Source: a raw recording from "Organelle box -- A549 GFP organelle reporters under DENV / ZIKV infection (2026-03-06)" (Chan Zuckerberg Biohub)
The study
Live A549 human lung adenocarcinoma cells, each well carrying one GFP-tagged organelle marker, are imaged in 3D every 6 h on a spinning-disk confocal in two uninfected wells, one Dengue-virus well and one Zika-virus well.

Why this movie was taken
It is one of 18 uninfected control fields with this marker (wells A1 and B1; this is A1), for comparison with 9 Dengue and 8 Zika fields. Left panel: GFP-tagged MAP4, a marker for microtubules, as a maximum projection that may not span the whole cell depth, shown with gamma 0.7 and fixed contrast; the brightest parts can saturate. Right panel: label-free phase of the same field, one plane. There are only 4 frames, at 0, 6, 12 and 18 h after the first; filming began a few hours after virus was added to the infected wells. Scale 0.353 µm per pixel. Cells can move, divide or detach unseen between frames, and bleaching, drift and focus are not corrected. No channel reports infection, and the virtual-stain channels are not shown. The field was not chosen for what it shows and may be uneventful.

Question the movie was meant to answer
How do the MAP4 signal, cell shape and cell number in uninfected cells compare across the four time points?

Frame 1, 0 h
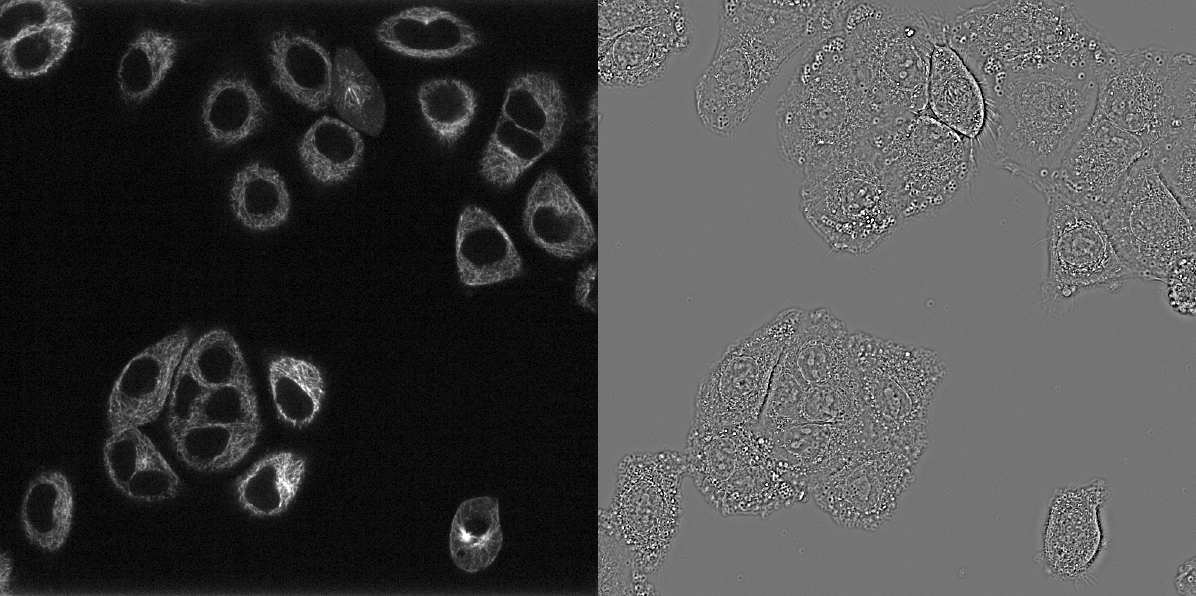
These A549 lung carcinoma cells grow as adherent epithelial islands, and their microtubules carry GFP-tagged MAP4, a protein that binds along the microtubule lattice and stabilises it. In interphase, microtubules position organelles and serve as tracks for transport; at mitosis they are rebuilt into a spindle while, in other work, phosphorylation loosens MAP4 from the lattice. In other cells Zika virus rearranges microtubules into a cage around its viroplasm (PMC8699624), so this uninfected field sets the baseline of array shape, growth and division over 18 h.

Most cells are now in interphase: MAP4 marks dense filament meshes wrapped around nuclei that exclude it. Phase shows cells spread well beyond these meshes, which cover only about half of the cell area, so the projection probably misses the thin, flat margins. In the lower island several nuclear spaces seem to share one mesh, but phase shows a cleft between two of them, so at least those are tightly packed separate cells; the lower-left cell looks binucleate.

Two cells are leaving interphase. One upper-island cell is almost certainly in early mitosis: its MAP4 is largely diffuse in the cytoplasm, short thick fibres radiate from a central aster or forming spindle, no nuclear void remains, and its edges are refractile with retraction fibres. The isolated cell at the lower right keeps a nuclear void cupped by two bright MAP4 foci about 7 µm apart, probably separating centrosomes before mitosis.

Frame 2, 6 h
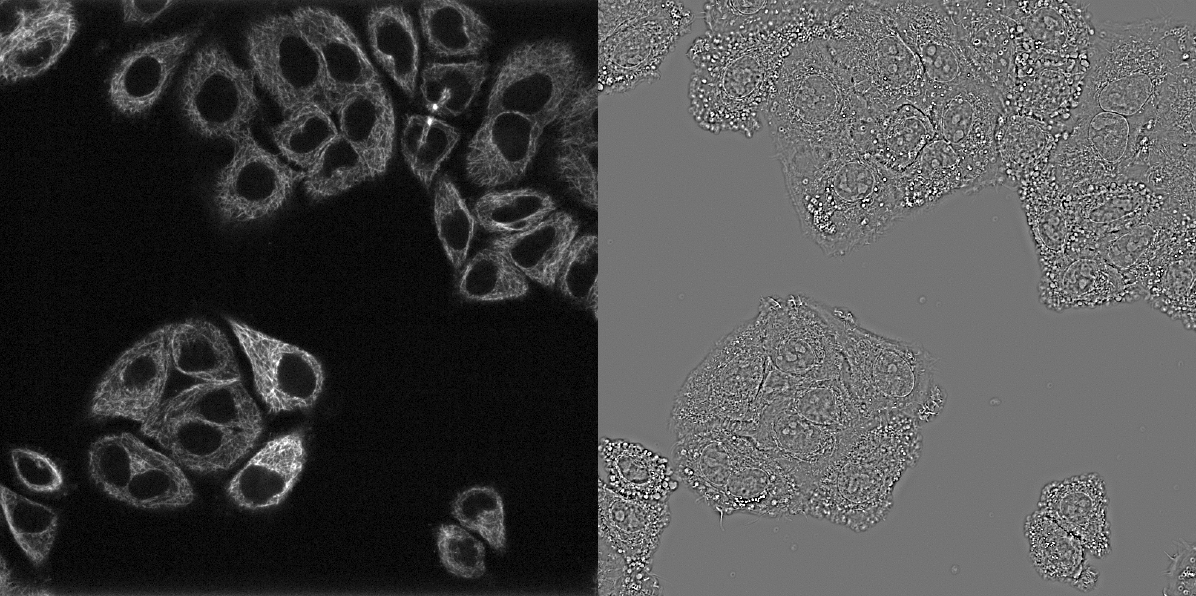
The uninfected cells are cycling: they dismantle their interphase arrays, divide and rebuild them. In the upper group, a daughter pair is finishing cytokinesis. MAP4 marks two bright microtubule bundles meeting across a narrow dark gap, the pattern of an intercellular bridge and midbody, where dense antiparallel packing often excludes labels. Each bundle runs back beside or over a nucleus, and both daughters already have cortical filaments, so the interphase array is returning before abscission.

The isolated cell has become two smaller adjoining cells, almost certainly by division, which fits its paired bright foci at 0 h having been separating centrosomes. The early mitotic cell is gone from its site, where small interphase cells now sit, which fits completed division, though 6 h is too long to trace it. More cells crowd the upper islands, and along the right-hand island's lower margin four compact cells stand where two larger ones were, through division and possibly immigration.

Interphase meshes now fill about three quarters of the cell area instead of about half. Other fields, including both uninfected wells, widen in the same step, so a lower focal plane probably accounts for much of it, more than spreading of these cells. The lower-left cell of the lower island still encloses two nuclear spaces, making binucleation likelier there.

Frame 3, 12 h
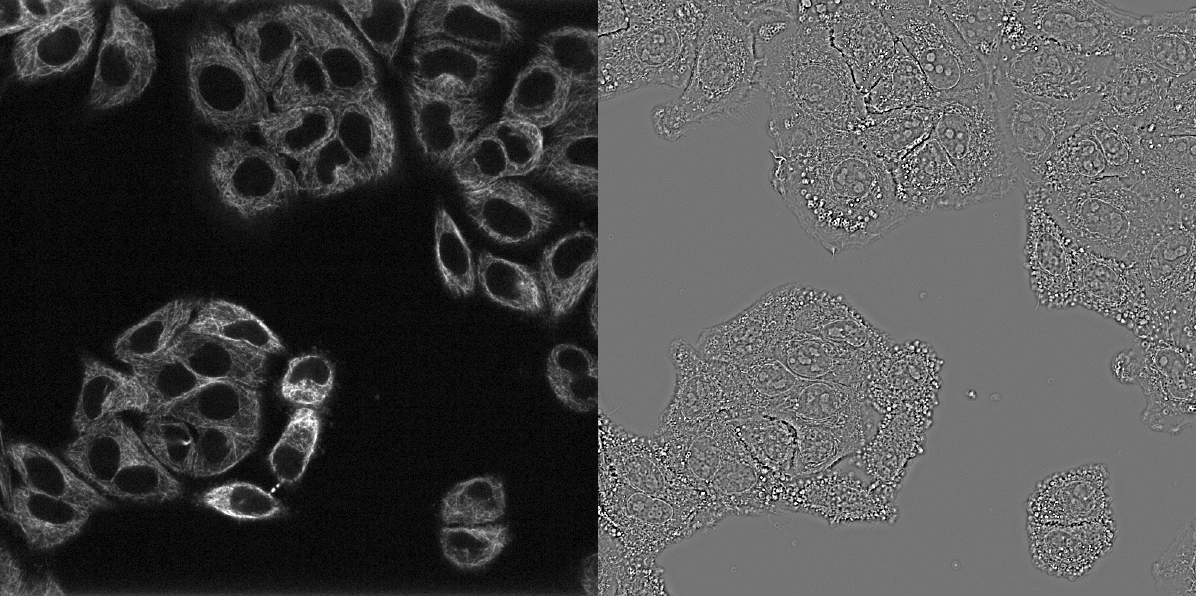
The uninfected cells keep dividing, and the lower island enlarges. Its MAP4-bright lower-right cell has almost certainly divided: two smaller, similarly bright cells sit there, joined by a thin bridge carrying two MAP4 spots about 2 µm apart. These are probably the microtubule bundles flanking a midbody. Both daughters already have interphase meshes, so, as in the 6 h pair, array rebuilding precedes abscission. The island's other bright cell has probably divided too, since two more bright cells now lie along its top and right margins. A further pair inside the island shares a dark cleft beside a short bright bundle, probably a late bridge or its remnant.

In the upper group, the 6 h bridge is gone and meshes fill the likely daughters, consistent with abscission. The isolated pair stays together without dividing again, pressed along a flatter interface.

The island now holds about 13 nuclei against about nine, a rise that four divisions would explain, though some cells may have moved in. Its narrow contact with the neighbouring left-edge cells has widened into a broad shared border. Its lower-left cell still encloses two nuclei, strengthening the case for binucleation. Elsewhere, filamentous MAP4 meshes persist without obvious collapse.

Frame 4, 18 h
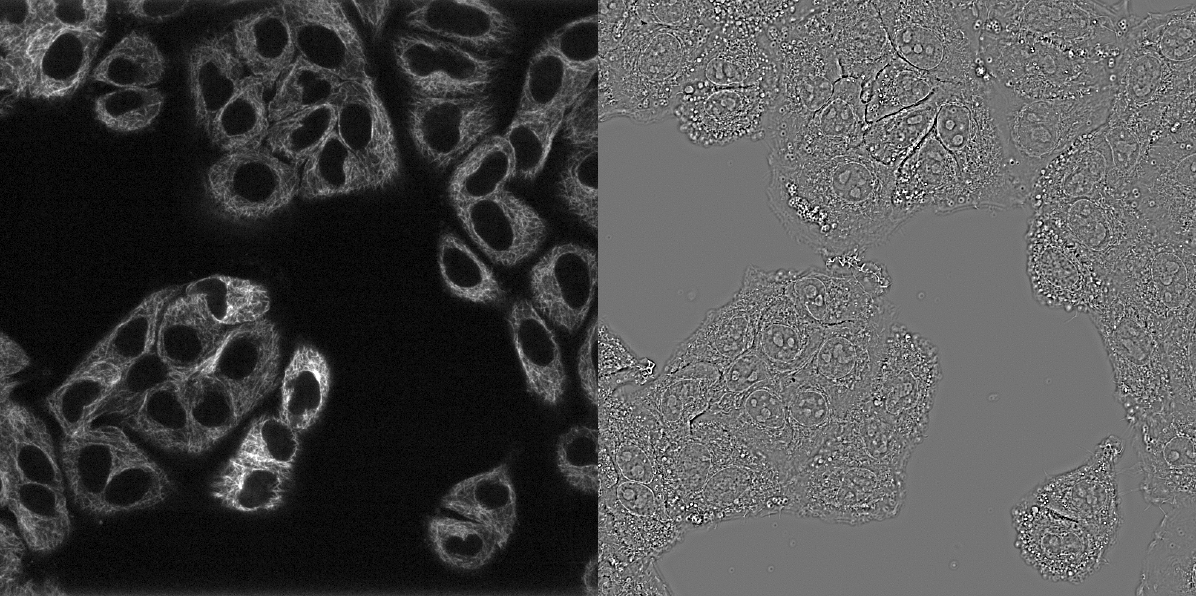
The uninfected cells keep dividing while finished pairs complete separation and spread. In the lower island, the bridge and its MAP4 spots are gone; the bright daughters now press together with full interphase meshes, so abscission has probably occurred. The bright bundle in the other pair's cleft has also disappeared, and both cells have broadened. The bright daughters remain brighter than most neighbours, suggesting inherited differences in MAP4-GFP level, though cell thickness could contribute.

The island still has about 13 nuclei, so it now gains ground by its cells spreading, with no net gain in number. Elsewhere, one upper-left cell has been replaced by two smaller, closely apposed cells, almost certainly daughters. A large cell in the upper group has probably divided too. The isolated pair has not, but one cell has extended a narrow process.

Phase shows right-hand cells advancing into open space and the lower island all but reaching the upper group; cells now cover about two thirds of the field, against about 60% six hours earlier. The lower-left cell still encloses two nuclei, so failed cytokinesis is possible. Through 18 h, this control retains filamentous, perinuclear arrays without general collapse.

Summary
These uninfected A549 cells pass through the cell cycle by converting one microtubule system into another. In interphase, MAP4 decorates a dense mesh around each nucleus. At division that mesh gives way to a spindle and then an intercellular bridge. The daughters rebuild their meshes before separating. The stages are seen in different cells, because 6 h gaps hide most of each division.

At 0 h most cells have interphase meshes; one, with diffuse MAP4, a central aster or forming spindle and refractile edges, is almost certainly in early mitosis, and the isolated cell has two bright foci, probably separating centrosomes. At 6 h a daughter pair shows two MAP4 bundles flanking a probable midbody, and the isolated cell has become two. At 12 h a second pair is joined by a thin bridge, while the earlier pair has lost its bridge. At 18 h the second bridge has gone too, consistent with abscission, and an upper-left cell has become two. The islands crowd and spread into open space, and the interphase meshes remain filamentous throughout.

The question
This movie answers the question partly. All four frames show persistent perinuclear MAP4 meshes without general collapse; brightness within the MAP4-positive area is nearly steady, rising by about a tenth, mostly by 6 h. The meshes broaden from about half to three quarters of the cell area between 0 and 6 h and then hold. Other fields, infected and uninfected, show a similar step, so imaged depth probably explains much of it. Cells stay spread and epithelial, with compact newborn daughters and closer contacts later, and their cover of the field grows from about 48% to 54, 60 and 68%. Counting nuclei by eye gives roughly 28, 38, 48 and 51, or 24, 32, 40 and 41 without those at the edges, with an error of several. Most of the rise comes by 12 h; division explains much of it, but edge crossing and the change in depth also contribute. The 6, 12 and 18 h frames show likely division products most clearly. One field cannot give a proliferation rate or show any difference from infected cells.

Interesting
1. The lower island's lower-left cell encloses two nuclei in all four frames. This could reflect failed cytokinesis or cell fusion. I am fairly confident of binucleation but not of its cause. A membrane and DNA label would confirm it, and imaging every few minutes would reveal its origin.

2. Two MAP4-bright cells at the lower island's right side at 0 and 6 h become about four bright cells along that margin and its top by 12 and 18 h, as expected if both divided. Daughters may inherit expression level, or brighter cells may simply be thicker. Confidence is moderate for the bridged pair and low for the others. Lineage tracking with a volume dye would separate these explanations.

3. Some nuclear spaces are indented beside dense MAP4, notably in the upper group at 12 h, and one cell of the isolated pair has a lobed nucleus at 18 h. Centrosomal microtubules may press on the nucleus, or recent mitosis may have shaped it. Confidence is low. Pericentrin and lamin staining, with brief nocodazole treatment, would test this.

